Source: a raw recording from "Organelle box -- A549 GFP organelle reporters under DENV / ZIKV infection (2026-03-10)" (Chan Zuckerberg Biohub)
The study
Live A549 human lung adenocarcinoma cells, each well carrying one GFP-tagged organelle marker (NPM1, H2BC21, ACTB, SLC3A2 or G3BP1), were imaged in 3D every 6 h on a spinning-disk confocal in two uninfected wells, one Dengue-virus well and one Zika-virus well per marker. The collection allows organelle reporters and cell form to be compared over time with and without virus.

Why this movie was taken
It is one uninfected control field (well A5) for G3BP1, a marker for stress granules. Nobody chose it for what it shows, so it may be uneventful. Left panel: GFP-G3BP1, maximum projection, which may not span the cells' whole depth; gamma 0.7, fixed contrast, brightest parts can saturate. Right panel: label-free phase of the same field, one plane, reconstructed from brightfield. Scale 0.353 µm per pixel. Only 4 frames, at 0, 6, 12 and 18 h after the first frame; cells can move, divide or detach unseen between them. No virus was added to this well; in infected wells filming began a few hours after virus addition. No correction for bleaching, drift or focus was added. Fields of one well may overlap and are not independent replicates.

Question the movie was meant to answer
Without virus, how is G3BP1 distributed in the cells, and do its distribution, its brightness, or the cells' number, shape and position change over 18 h?

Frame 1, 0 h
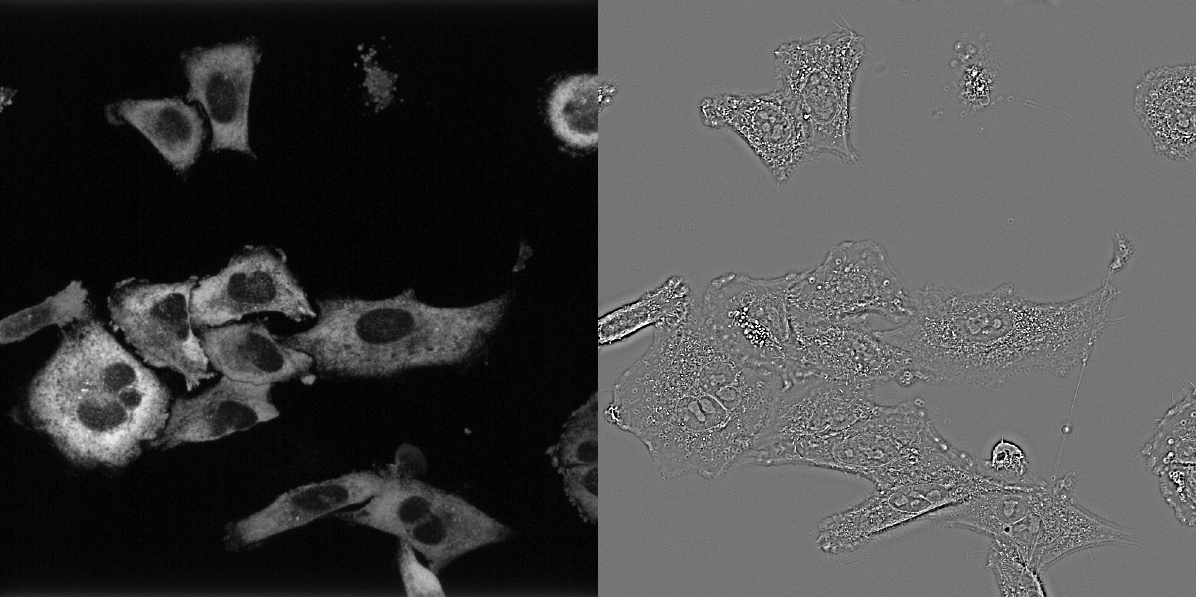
These A549 cells are mostly unstressed by the G3BP1 readout: the protein is spread through the cytoplasm and largely kept out of the nuclei, which stand out as dark ovals. G3BP1 binds RNA. From other work, when translation initiation stalls and mRNAs come off ribosomes, G3BP1 condenses with them into stress granules, which dissolve as translation recovers. Dengue and Zika viruses are known to interfere with this response, so this uninfected well tests how the reporter and cells behave without virus.

Nearly all cells show only fine cytoplasmic mottling, the small dark gaps probably being vesicles or other organelles that exclude G3BP1. The brightest large cell has a few compact puncta near its nuclei; these could be small granules, but one frame cannot identify them. That cell has two large nuclear profiles and a small one, suggesting failed division or missegregation, and a cell in the lower group also appears binucleate. Brightness differs between neighbours, through expression level or cell thickness, and a spread cell visible in phase below the main cluster has almost no GFP, so probably barely expresses the reporter.

The cells are sparse, flat and adherent, with ruffled or tapered edges. A fragmented, weakly fluorescent remnant suggests one cell had already died.

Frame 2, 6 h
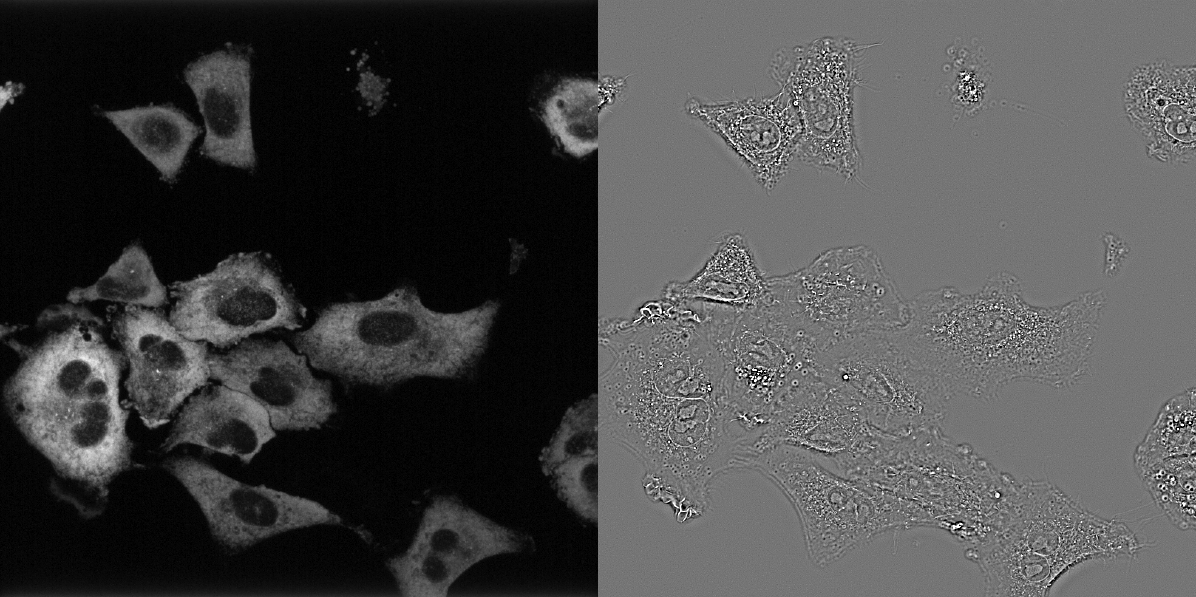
The cells keep G3BP1 dispersed in the cytoplasm and largely out of the nuclei, so there is no sign of a broad stress-granule response while they crawl and reshape. The large bright cell still has three nuclear profiles and a few puncta beside them, which strengthens the multinucleate reading. One or a few puncta also show in several neighbours. They are too sparse to suggest a widespread translation arrest, and could be small condensates or vesicles.

Most movement is in the cluster. The dim slender cell that lay against the large cell has left its place at the field edge, and a triangular cell of similar brightness now sits above the group, about 35 µm away; it is probably the same cell after migrating. In the lower group, an elongated cell has apparently spread into a broad tapered shape and moved about 20 µm toward the cluster, leaving the binucleate cell it had touched. The brighter slender cell beside that binucleate cell has moved out of the field. The large cell has dark vacuoles beside a ruffled edge, possibly from macropinocytosis, though that edge may belong to a dim neighbour.

The small rounded body on the lower group is gone, so it detached, moved or respread unseen. No division is captured.

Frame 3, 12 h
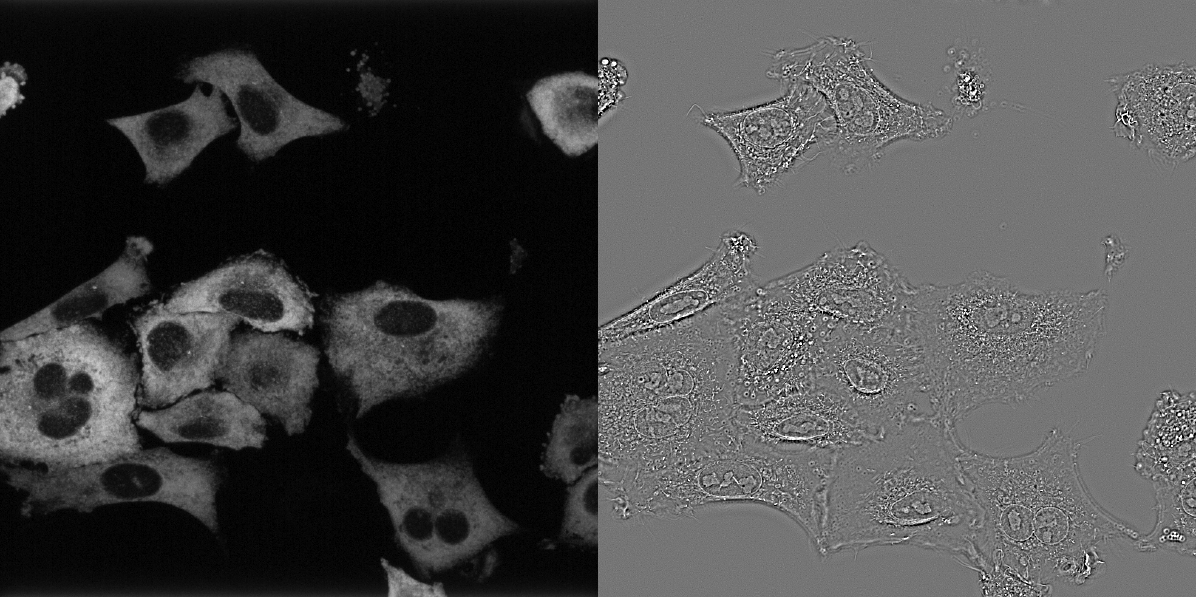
The cells still keep G3BP1 dispersed in the cytoplasm and mostly out of their nuclei, so another six hours of culture and crawling have not triggered a broad stress-granule response. The multinucleate cell keeps its three nuclear profiles but shows fewer distinct puncta, while several neighbours retain just one or two. Such sparse spots could be small condensates or vesicles, and cannot be tracked at this interval.

The cluster continues to rearrange. The triangular cell has stretched into a spindle along the multinucleate cell, which looks broader. The tapered cell has apparently crawled another 45 µm or so to lie alongside that cell; a similar streak within its nucleus, perhaps an envelope fold, supports its identity. The binucleate cell has moved fully into view, still with both nuclei. Phase shows the almost GFP-negative cell persisting between these two.

One dim cluster cell has a smaller, blurrier nuclear shadow, probably because cytoplasm overlies the nucleus in projection: phase still outlines a larger oval nucleus there. A bright cell has come in at the lower edge, possibly the slender one that left earlier, and a blebbing bright cell is edging in beside the isolated upper group. No division is captured.

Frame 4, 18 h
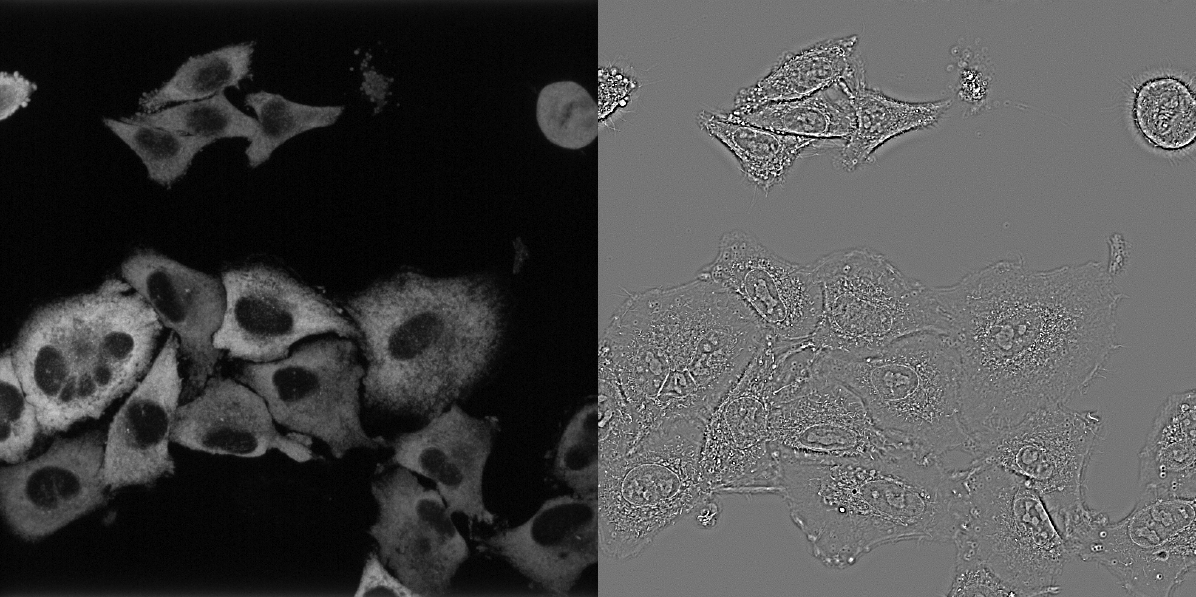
The cells are proliferating without a broad stress-granule response: G3BP1 stays dispersed and mostly outside interphase nuclei, with only sparse puncta. In the isolated upper group, two cells have become four smaller ones, best explained by both dividing unseen; their nuclear shadows are only about 80-110 µm², against roughly 135-180 µm² in the two cells before. The right-edge cell has rounded up for mitosis. G3BP1 fills it with no oval nuclear shadow, as expected once the nuclear envelope has broken down, except for a dark bar about 10 µm long and 3 µm wide across its middle. That bar is probably the metaphase plate seen edge-on, where packed chromosomes leave little room for G3BP1.

The bright multinucleate cell now has about five unequal nuclear profiles, and an equally bright cell with at least two lies beside it at the field edge. An abnormal mitosis may have scattered chromosomes into several nuclei and produced both cells, but lobulation of the existing nuclei and a neighbour crawling in would look the same at this interval. Two cells with lobed or paired nuclei now occupy the binucleate cell's place, possibly its daughters.

The cluster has reshuffled. The dim cell's nucleus is now sharply excluded at full size, which fits cytoplasmic overlap as the reason for its earlier blur. The almost GFP-negative cell is still spread below the cluster in phase.

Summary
G3BP1 binds RNA and can condense with stalled mRNAs into stress granules. In these uninfected A549 cells it stayed dispersed through the cytoplasm and largely outside interphase nuclei at 0, 6, 12 and 18 h, consistent with no broad translation arrest. Fine mottling and sparse puncta were the only visible substructure.

Meanwhile the cells crawled, spread and multiplied. By 6 h the cluster had rearranged, a slender edge cell had probably become the triangular cell above it, and a cell from the lower group had migrated toward the cluster. That triangular cell was a spindle at 12 h. By 18 h the two isolated upper cells had become four smaller ones with smaller nuclei, best explained by two unseen divisions. The right-edge cell had rounded; G3BP1 filled it except for a thin central bar, probably a metaphase plate, as expected after mitotic envelope breakdown. One multinucleate cell kept three nuclear profiles through 12 h, but about five were visible at 18 h.

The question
Largely answered for this field. All four frames show diffuse cytoplasmic G3BP1, mostly excluded from interphase nuclei, with no field-wide granule response. The reporter can reveal one: in the Dengue and Zika fields compared, many cells carry numerous bright granules by 12-18 h, whereas strong spots here stay near zero. The probable mitotic cell at 18 h is the clear change in distribution. Brightness differs strongly between cells. The median over GFP-positive area falls modestly, by about 17% over 18 h, but individual cells differ: the upper pair dims steadily to 12 h while a bright cluster cell does not. A stationary cell remnant also dims by about 30%, so bleaching, cell spreading and a changing set of cells could explain the fall without less G3BP1. Cell number rises from about 15 or 16 to about 21, most clearly in the upper group between 12 and 18 h, though edge crossings contribute and prevent an exact count. Shapes and positions change in every interval. Granules that form and dissolve within six hours would be missed, and one field cannot represent all uninfected cells.

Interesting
First, the multinucleate cell gains nuclear profiles between 12 and 18 h, and they now curve around a central cytoplasmic zone. This could follow a multipolar or failed mitosis, with nuclei gathered around centrosomes. The extra profiles are clear; the cause is a guess, since nuclear lobulation is possible. Film a DNA and centrosome marker every few minutes.

Second, sparse puncta appear in otherwise unstressed cells, often one or a few close to the nucleus, and similar ones occur in other uninfected fields. They could be small stress granules, other condensates, reporter in vesicles or something near the centrosome; confidence in any identity is low. Co-stain for poly(A) RNA, eIF3, lysosomes and centrosomes, and test whether cycloheximide, which blocks stress-granule assembly in other cells (PMC5014549), removes them, with arsenite as a positive control.

Third, a spread cell visible in phase in all four frames has almost no GFP. It may have silenced or lost the reporter, or be an unedited cell; I am confident of the low signal, not the reason. Sort dim cells, genotype them, and compare endogenous G3BP1 and arsenite responses with bright cells.

